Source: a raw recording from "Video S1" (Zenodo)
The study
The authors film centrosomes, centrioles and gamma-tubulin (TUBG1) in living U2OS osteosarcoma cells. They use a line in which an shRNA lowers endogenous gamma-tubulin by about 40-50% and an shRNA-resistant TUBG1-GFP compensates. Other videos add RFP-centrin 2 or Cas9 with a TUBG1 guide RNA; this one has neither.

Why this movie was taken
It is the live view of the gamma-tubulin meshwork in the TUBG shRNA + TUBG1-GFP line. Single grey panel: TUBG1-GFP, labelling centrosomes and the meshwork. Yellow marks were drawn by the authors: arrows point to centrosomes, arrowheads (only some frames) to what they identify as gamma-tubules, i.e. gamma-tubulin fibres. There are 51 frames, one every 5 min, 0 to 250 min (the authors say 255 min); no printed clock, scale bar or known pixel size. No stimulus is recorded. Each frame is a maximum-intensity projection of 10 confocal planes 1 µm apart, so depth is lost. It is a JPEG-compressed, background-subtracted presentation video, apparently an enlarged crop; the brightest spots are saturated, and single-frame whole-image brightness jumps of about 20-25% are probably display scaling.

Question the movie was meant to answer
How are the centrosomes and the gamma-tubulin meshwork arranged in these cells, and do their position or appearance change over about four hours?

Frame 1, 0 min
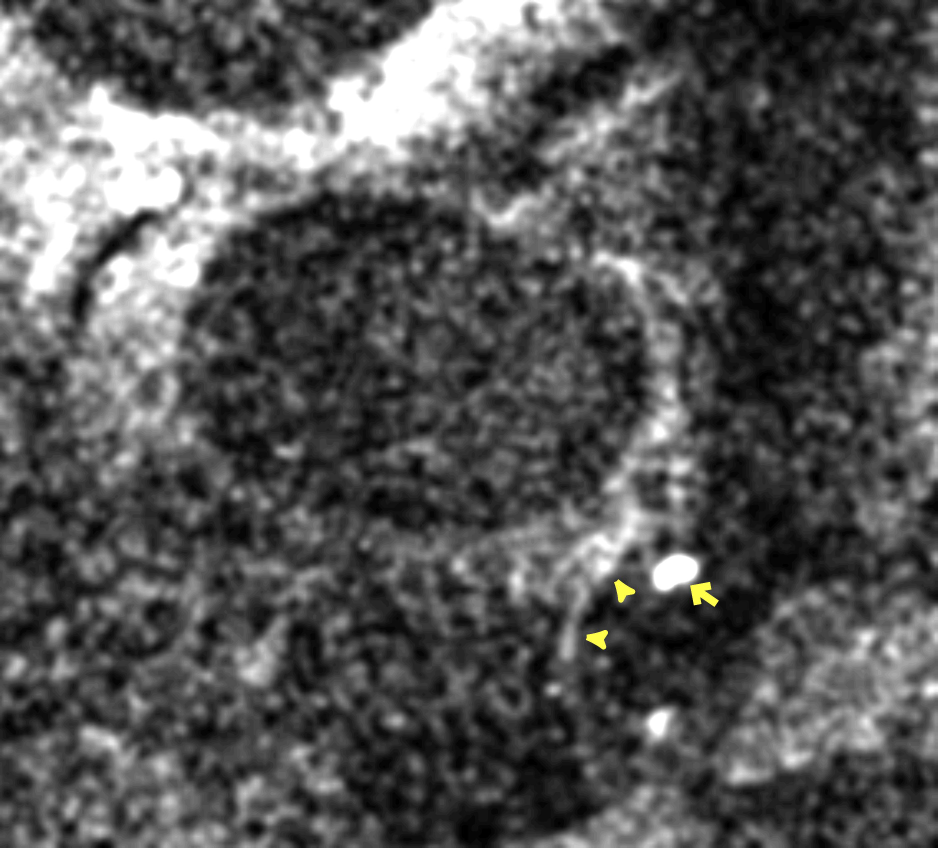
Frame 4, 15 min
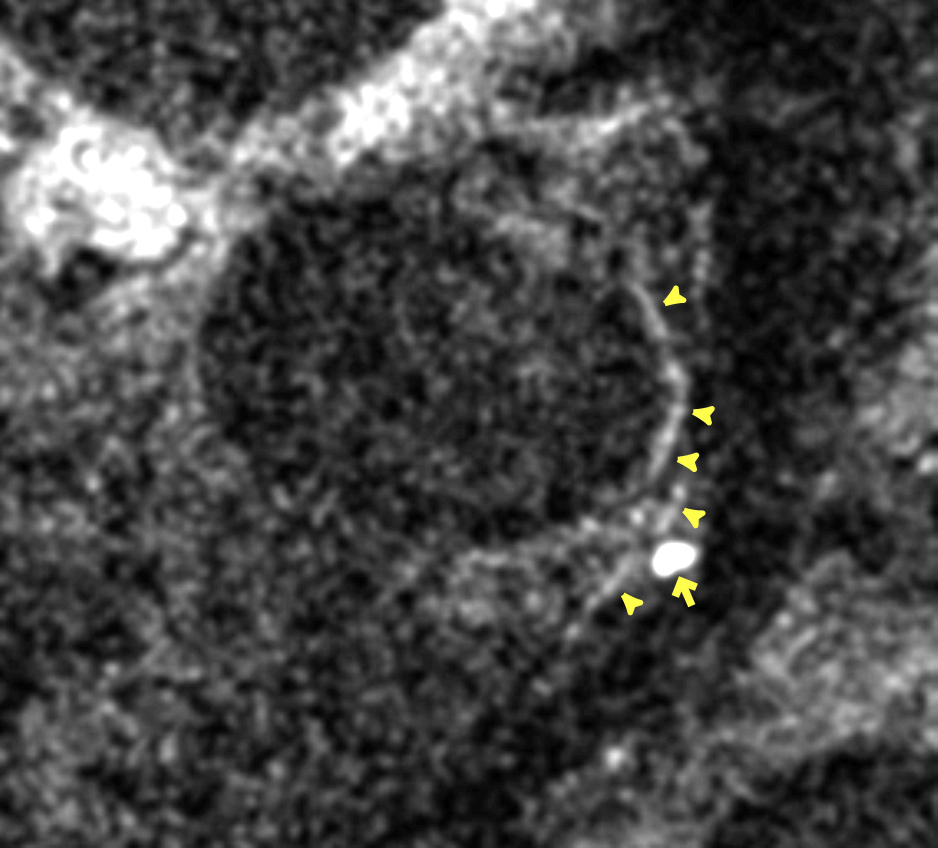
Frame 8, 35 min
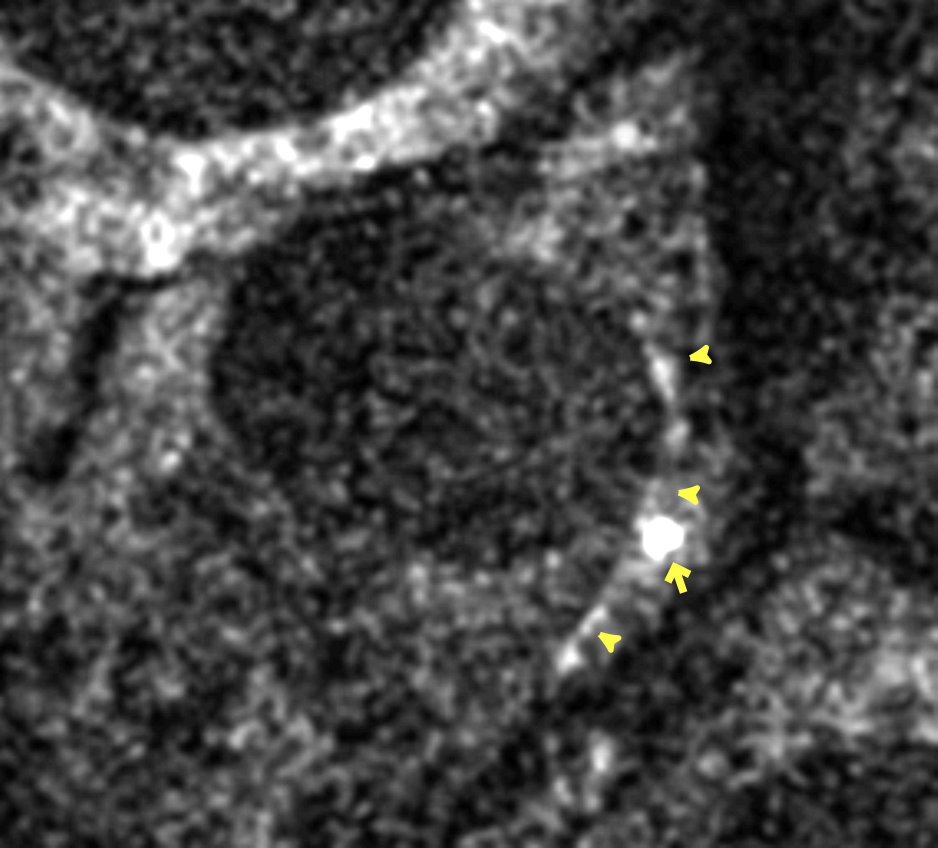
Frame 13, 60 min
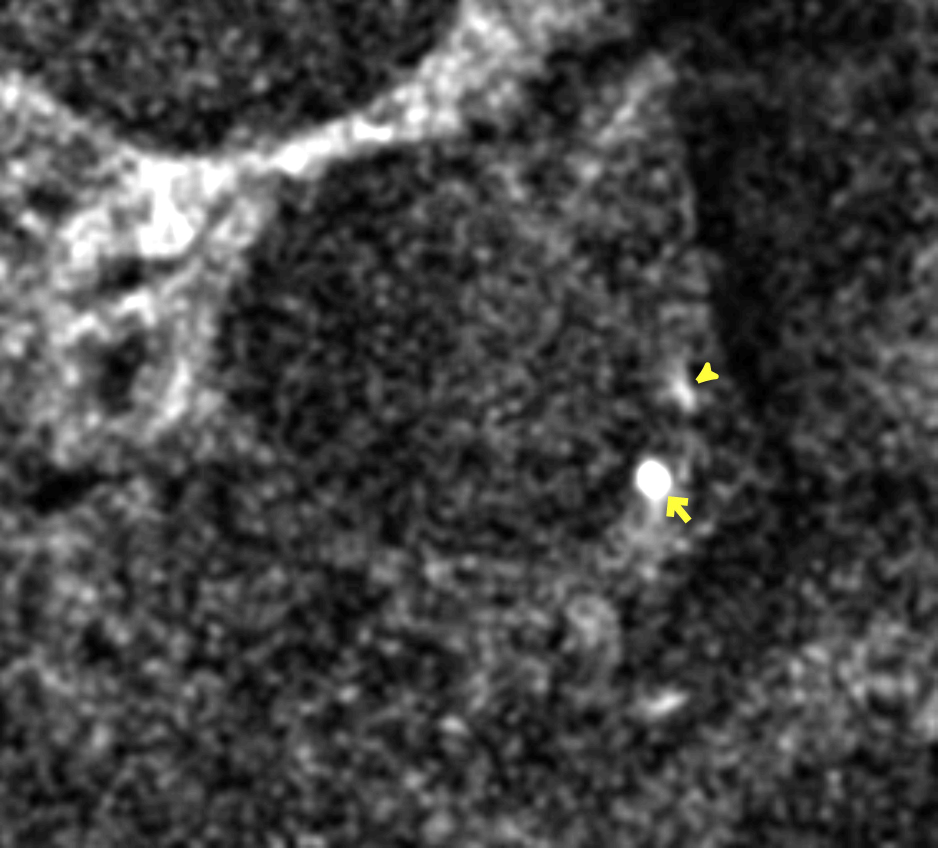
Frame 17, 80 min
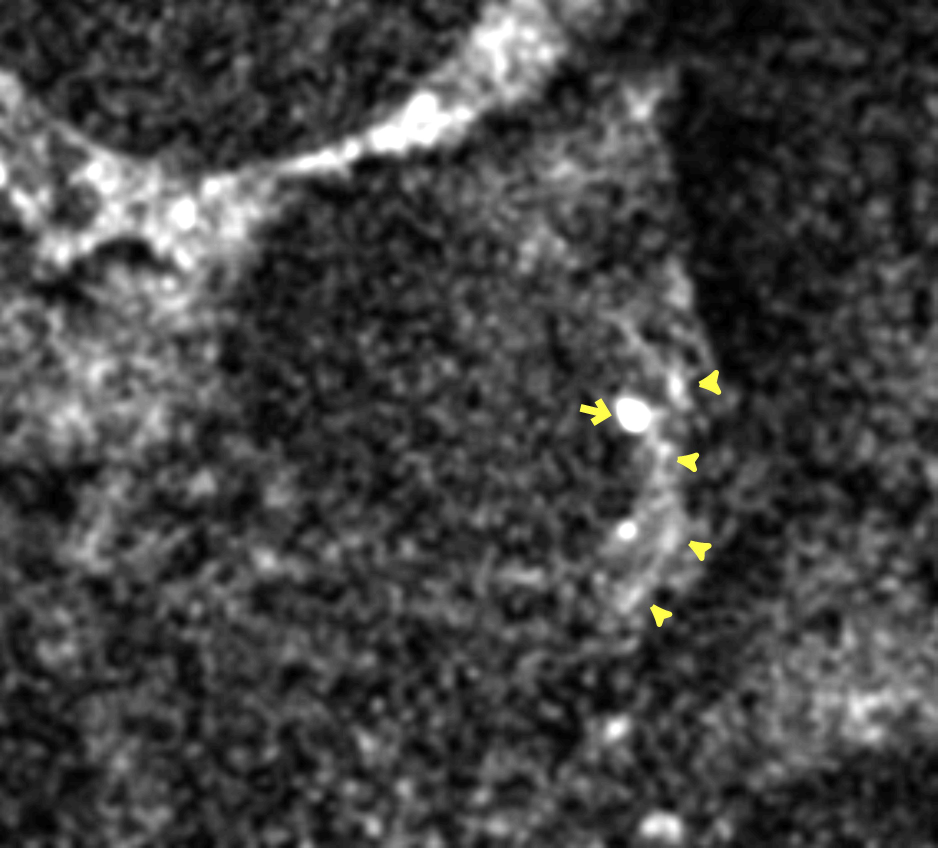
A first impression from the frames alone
The rear strand occupies roughly the same lane as the strand beside the centrosome at the start. Seen: at 0-40 min a strand runs obliquely outward from near the centrosome. The centrosome then leaves, and the strand is indistinct around 50-75 min. A line returns at 85 and 100 min and is clear at 110-120 and 135-190 min, with nearly the same place and slope although the centrosome is now far along the nuclear edge. The dense bend at 140-160 min also lies close to where the centrosome began. The notes treat these as separate strands. Inference: a lasting feature may be revealed repeatedly, such as a microtubule or intermediate-filament bundle that carries gamma-tubulin, a fibre left anchored after the centrosome detached, or a cell fold or margin. A stationary lane also argues against the whole perinuclear cytoplasm rotating with the centrosome. Focus and shared drift limit certainty about identity.

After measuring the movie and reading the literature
Gamma-tubulin line seen after the centrosome leaves
In one human cell, a line of tagged gamma-tubulin is seen beside the centrosome at first and in roughly the same strip for about three hours after the centrosome starts to move off, but it shifts and bends, and it may not be one and the same fibre.

This is one lane in one cell in one movie. The tests that would prove a single lasting strand, namely depth and frame-to-frame continuity, cannot be run on a maximum projection every 5 min. The test for my first explanation, a cell margin, came out mostly against it.

What is seen: the centrosome begins at the lower-right side of the nucleus and travels around it. A TUBG1-GFP line at first passes close to it. With the authors' marks masked, a ridge in this lane beats the best of 20 controls in 12 of 14 averaged windows to 225 min, failing at 125-135 and 215-225. In single frames, 30 of 37 at 20-200 min exceed the null's 95th percentile, but only 4 of 14 outside that range. After about 225 min the lane is not convincing.

The first reader's 'same place' is approximate. Positions at 15-45 and 120-200 min overlap within about one width, yet the lane moves out to about +30 px by 100 min and back to -16 px. It reverses its curvature, lengthens from about 200 to over 300 px and turns by about 20-30 degrees. Landmarks drift differently, so this cannot be registered away. The apparent loss at 50-75 min is a dip: 3 of 6 frames fail, but averaging 60-75 min recovers the ridge.

What is it? A margin predicts a bright inside and an empty outside. The step beats its null in only 4 of 15 windows, vanishes or reverses at 95-120 and 230-250 min, and the outside is never as dark as the open cleft. A lasting line at some border of thicker cytoplasm remains my first choice, at only about 35%. A succession of fibres in one corridor is nearly as likely: the line shifts inward by 6-18 px between 115 and 120 min and by up to 30 px between 125 and 130, with two lines near the bend just before.

Processing matters. Rolling-ball subtraction, used on all the paper's images, makes a false rim at a plain step in simulation. The lane exceeds the 90th percentile of other step-like places in 5 of 7 sampled windows, and it persists when no step is present, so processing alone is less likely but not excluded. Projection may merge depths, and averaging may join separate lines.

The source marks the strands but, in what I read, does not follow the lane. The nearest paper I opened, PMC8219688, describes such gamma-tubules as transient. What is new is small: hours of occupancy of a loose lane in one cell, cause untested.

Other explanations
(1) Successive fibres or bundles in one favoured corridor, about 30%. For: 7 of 37 single-frame gaps at 20-200 min, the 115-130 min shifts, two lines near the bend at 110 min, and the lab's own description of gamma-tubules as transient. Against: averaged windows show no clear gap.
(2) A lasting fibre independent of the centrosome and not tied to a border, including one left anchored after detachment, about 20%. For: ridge above both flanks; thin and long with weak step in several late windows. Against: in the first frames it passes beside the centrosome rather than clearly starting there; it shifts and lengthens; a perinuclear line still links the bend to the centrosome at 110-150 min.
(3) Processing and projected thickness with no fibre, about 15%. For: simulated rolling-ball subtraction makes a bright rim at a plain step; some other step-like places in the movie reach ridge scores of 0.66-1.30. Against: in 5 of 7 sampled windows the lane exceeds the 90th percentile of 40-60 other step-like places (not at 0-15 or 200-210 min), and a ridge persists at 95-120 min when no step is present.
Microtubule or vimentin carriers cannot be tested with one channel. Rotation of the perinuclear cytoplasm is neither supported nor refuted: the lane is not stationary.

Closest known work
Nearest: PMC8219688 (opened, passages only). Same TUBG-shRNA/TUBG1-GFP U2OS system; cytosolic gamma-tubules 'transiently formed close to the PCM and/or nuclear envelope'. Same kind of strand and place. Left as new: only that, in one cell, a strand is seen in roughly one lane for hours; whether it is one strand is open.
PMC10488117 (opened): the same movie; centrosome moves along gamma-tubules; no lane analysis.
PMC6214090 (opened, passages only): gamma-tubules are cytosolic fibres containing gamma-TuRCs and pericentrin; no persistence in the passages read.
PMC11862694 (opened, passages only): TUBG loss alters microtubule and vimentin networks; no lane.
PMC8213705 (not opened; search abstract): vimentin stabilises microtubules in vitro; a lead only.

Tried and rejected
Cell margin as the firm answer: weakened by a check (step above null in 4 of 15 windows; outer flank brighter than the open cleft in 15 of 15).
Hand-placed neighbour margin as a control: one line, broad and ambiguous; replaced by a sample of step-like places in a check, which were chosen automatically and may include edges of fibres, nuclei and the authors' mark-filled areas.
Rigid registration: landmarks disagree. A first phase-correlation attempt failed on a software error, and the bright spot below the strand wanders and its tracker sometimes jumps.
Path tracing is unreliable near the masked centrosome and the bend. Single-frame peak picking jumps to +40 to +50 in several late frames.
Searches found no paper on a lasting gamma-tubulin lane left after a centrosome moves; they cover titles and abstracts in open PMC only.
Projection, averaging and excerpting: the maximum projection can merge lines from different depths into one lane; averaging 15-20 min can join separate short-lived lines and hide gaps; background subtraction can sharpen borders; the enlarged crop hides where the line ends.

